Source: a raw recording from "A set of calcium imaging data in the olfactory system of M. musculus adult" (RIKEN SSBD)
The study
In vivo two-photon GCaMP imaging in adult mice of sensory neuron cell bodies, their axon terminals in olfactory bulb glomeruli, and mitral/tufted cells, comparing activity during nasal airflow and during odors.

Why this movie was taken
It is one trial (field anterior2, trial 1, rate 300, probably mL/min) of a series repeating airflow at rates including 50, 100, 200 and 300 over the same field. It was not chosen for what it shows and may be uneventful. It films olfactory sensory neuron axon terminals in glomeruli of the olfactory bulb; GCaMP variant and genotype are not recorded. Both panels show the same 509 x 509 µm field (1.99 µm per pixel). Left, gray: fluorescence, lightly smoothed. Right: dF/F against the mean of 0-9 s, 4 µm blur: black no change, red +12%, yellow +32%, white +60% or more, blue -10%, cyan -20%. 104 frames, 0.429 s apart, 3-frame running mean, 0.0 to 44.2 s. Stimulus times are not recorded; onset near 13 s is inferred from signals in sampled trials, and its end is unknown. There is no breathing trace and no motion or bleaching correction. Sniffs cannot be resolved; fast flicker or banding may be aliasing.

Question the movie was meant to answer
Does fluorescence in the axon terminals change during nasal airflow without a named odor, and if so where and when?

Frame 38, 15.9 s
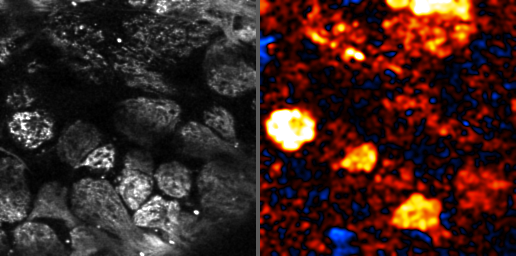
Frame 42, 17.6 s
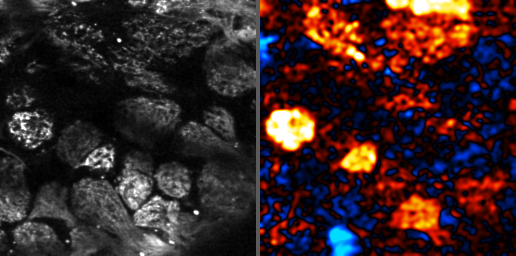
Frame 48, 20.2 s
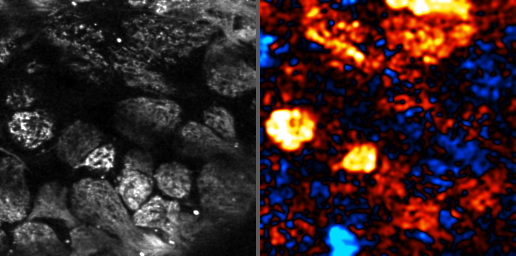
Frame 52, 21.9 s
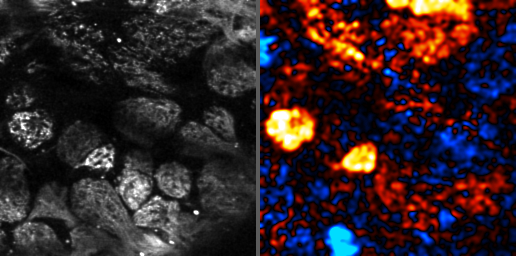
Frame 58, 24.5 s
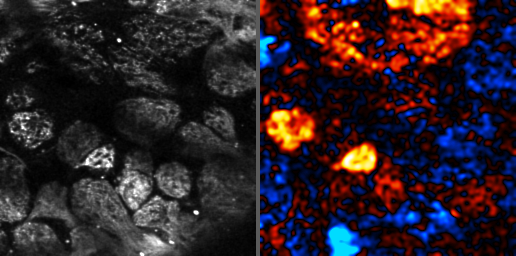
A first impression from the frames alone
Two distant patches lose signal during the flow with a lag of about 2 s at both onset and end. Frames: the decrease begins near 15.4 s, about 2 s after the first rises, and deepens smoothly to the -20% display floor. It begins to reverse only around 26-27 s, about 2 s after the excited channels collapse, and at the lower edge is gone by 30.0 s. The distant patch follows the same course more weakly. Inference: a similar lag at both ends points to a slow process between flow and signal. Loss of tonic receptor activity with slow calcium clearance could do it. A so far neglected alternative is local blood-volume increase, since dilation of an overlying vessel absorbs light and lags activity by a second or more. Flow-locked focus shift is a third. If neural, air alone would silence some receptor channels while exciting others.

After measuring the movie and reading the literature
Air through the nose dims two smell-input patches
In 6 of 6 recordings of one field in a mouse's smell center, air flowing through the nose dimmed one glomerulus-shaped patch and a second patch of smell-nerve endings by about 16-43%, starting later and recovering more slowly than the endings that brightened; the cause is untested.

What was not tested comes first: there is no calcium-insensitive label, vessel dye, axial-motion record, cell-body imaging or zero-flow trial, so the cause of this dimming is inference.

What is seen is solid. Two patches dim during flow in 6 of 6 movies of this one field: a glomerulus cut by the lower edge (20-43%) and terminals at the left edge above the lacy glomerulus (16-39%). No pre-flow sham window in any measured region went beyond 3%. Both falls grade with flow rate (rho -0.94, n = 6, one trial each at 50, 100 and 200). The six are repeats of one field, presumably one mouse. The 3-frame average can blur timing by about one frame but cannot create a fall lasting over 10 s.

The timing claim is half right. In this trial the decreases reach half size 2.1-2.5 s after the lacy glomerulus, and the lower one recovers 2.6 s after it, back to baseline at 30.0 s. But with the surround subtracted the fall has begun by 14.6-15.0 s. Across trials the end lag runs from 0.9 to 3.9 s in the lower patch and from 3 to 13 s in the left one, which failed to return fully in 3 of 6 movies. 'Slow in both directions' is safe; a matched 2 s delay is not. Nor are these the only decreases: another glomerulus falls beyond 10% in 3 of 6 movies, and one at the left-middle edge late in the flow.

The lower fall stops at the glomerular border in 6 of 6 (0.53-0.78 inside, 0.96-1.02 just outside), and fine texture keeps its place about as well as in unaffected neighbors. That argues against focus shift or a vessel shadow. Against my reading: border spots dimmed at rate 300, proportional fading also fits absorption, and neighbors dimmed by up to 12% in 100_2. I put a true calcium decrease at about 80%, and lost tonic sensory drive as its main cause at about 55%. Presynaptic inhibition stays open; a small rise precedes the fall at rates 50 and 100. Flow as a mechanical cue cannot be separated from removal of an ambient odorant.

The nearest paper opened, PMC7335155, already reports inhibitory odor responses in these terminals; PMC13116878 ties resting glomerular calcium partly to sensory firing. What may be new is the same sign with airflow alone. The probable source, Iwata et al. 2017, and its companion on inhibition could not be opened and may show it.

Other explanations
1. Presynaptic (GABA-B/D2) inhibition, about 20%. For: later than excitation. In 50_3 and 100_2 a rise of about +0.03 (baseline SD about 0.02) just precedes the fall, so brief excitation followed by feedback is possible there. Against: half-size fall at rate 50 with a small lacy plateau; PMC7335155 states that GABA-B suppression is largely intraglomerular, and no ring-subtracted rise precedes the fall in 300_1-3. Not excluded.

2. Change of odor environment (washed-out ambient odorant or a suppressive trace in the air), about half of the tonic-drive probability. For: slow recovery, grading. Against: PMC13116878 found no significant group change with clean air. Not testable here.

3. Blood-volume absorption, about 12%. For: lag of a second or more, proportional fading, border spots. Against: glomerular outline, outer band unchanged in 6 of 6, dark gap unchanged, size of loss. No vessel map.

4. Focus shift, about 6%. Against: texture kept as in neighbors, sharp border, same sign despite offsets of up to 2 px between trials. Axial motion not measured.

5. Noise, bleaching, display floor, averaging: rejected (sham windows, recovery, gray-panel traces).

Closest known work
NEAREST OPENED: PMC7335155 (Zak et al. 2020). Images mouse sensory-neuron terminals and somata and states that inhibitory responses occur, more easily detected in glomeruli than in cell bodies. Same: compartment and sign. Left as new, if not in the unreadable source: the fall occurs with airflow and no named odor, grades with rate, and is slower than the excitation beside it.

PMC13116878 (opened): resting glomerular calcium depends partly on endogenous and airflow-evoked sensory firing; nostril plugging lowers it; clean air at 300 mL/min had no significant group effect, a few glomeruli changed slightly up or down during its manipulations. Cites Iwata 2017 and Carey 2009 for airflow responses in about 50% of glomeruli. Differs: ratio indicator, resting maps, minutes.

PMC3578271 (opened): an odor lowered OGB-1 signal at one glomerulus; tonically firing juxtaglomerular cells were inhibited with falling calcium. Differs: postsynaptic cells, odors.

PMC9352350 (opened): input mapping with empty controls; passages read report no decrease.

PMC5676773 (not opened; abstract): odor-evoked inhibition of constitutive receptor activity in Drosophila.

PMC4826873 (not opened; abstract): odorants inhibit mammalian receptor neurons by phosphoinositide signaling.

Inagaki et al. 2020 (not openable; title cited).

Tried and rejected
Display floor or color map (gray-panel traces show the same fall). Lateral drift (fall persists after registration). Bleaching (lower patch recovers fully). Chance: sham windows never beyond -0.03. Field-wide darkening: outer band 0.96-1.02, but 100_2 has a partial shared dimming. Small bright spots as calcium-insensitive controls: inconclusive, because distant ones are clipped and border ones vary. Fixed 2 s delay at both ends: not stable. The 50_3 lacy half-off time is poorly defined because its plateau is small. Left patch did not return within 2 SD in 3 of 6 movies (300_2, 300_3, 200_1), so slow drift may contribute to its late recovery.

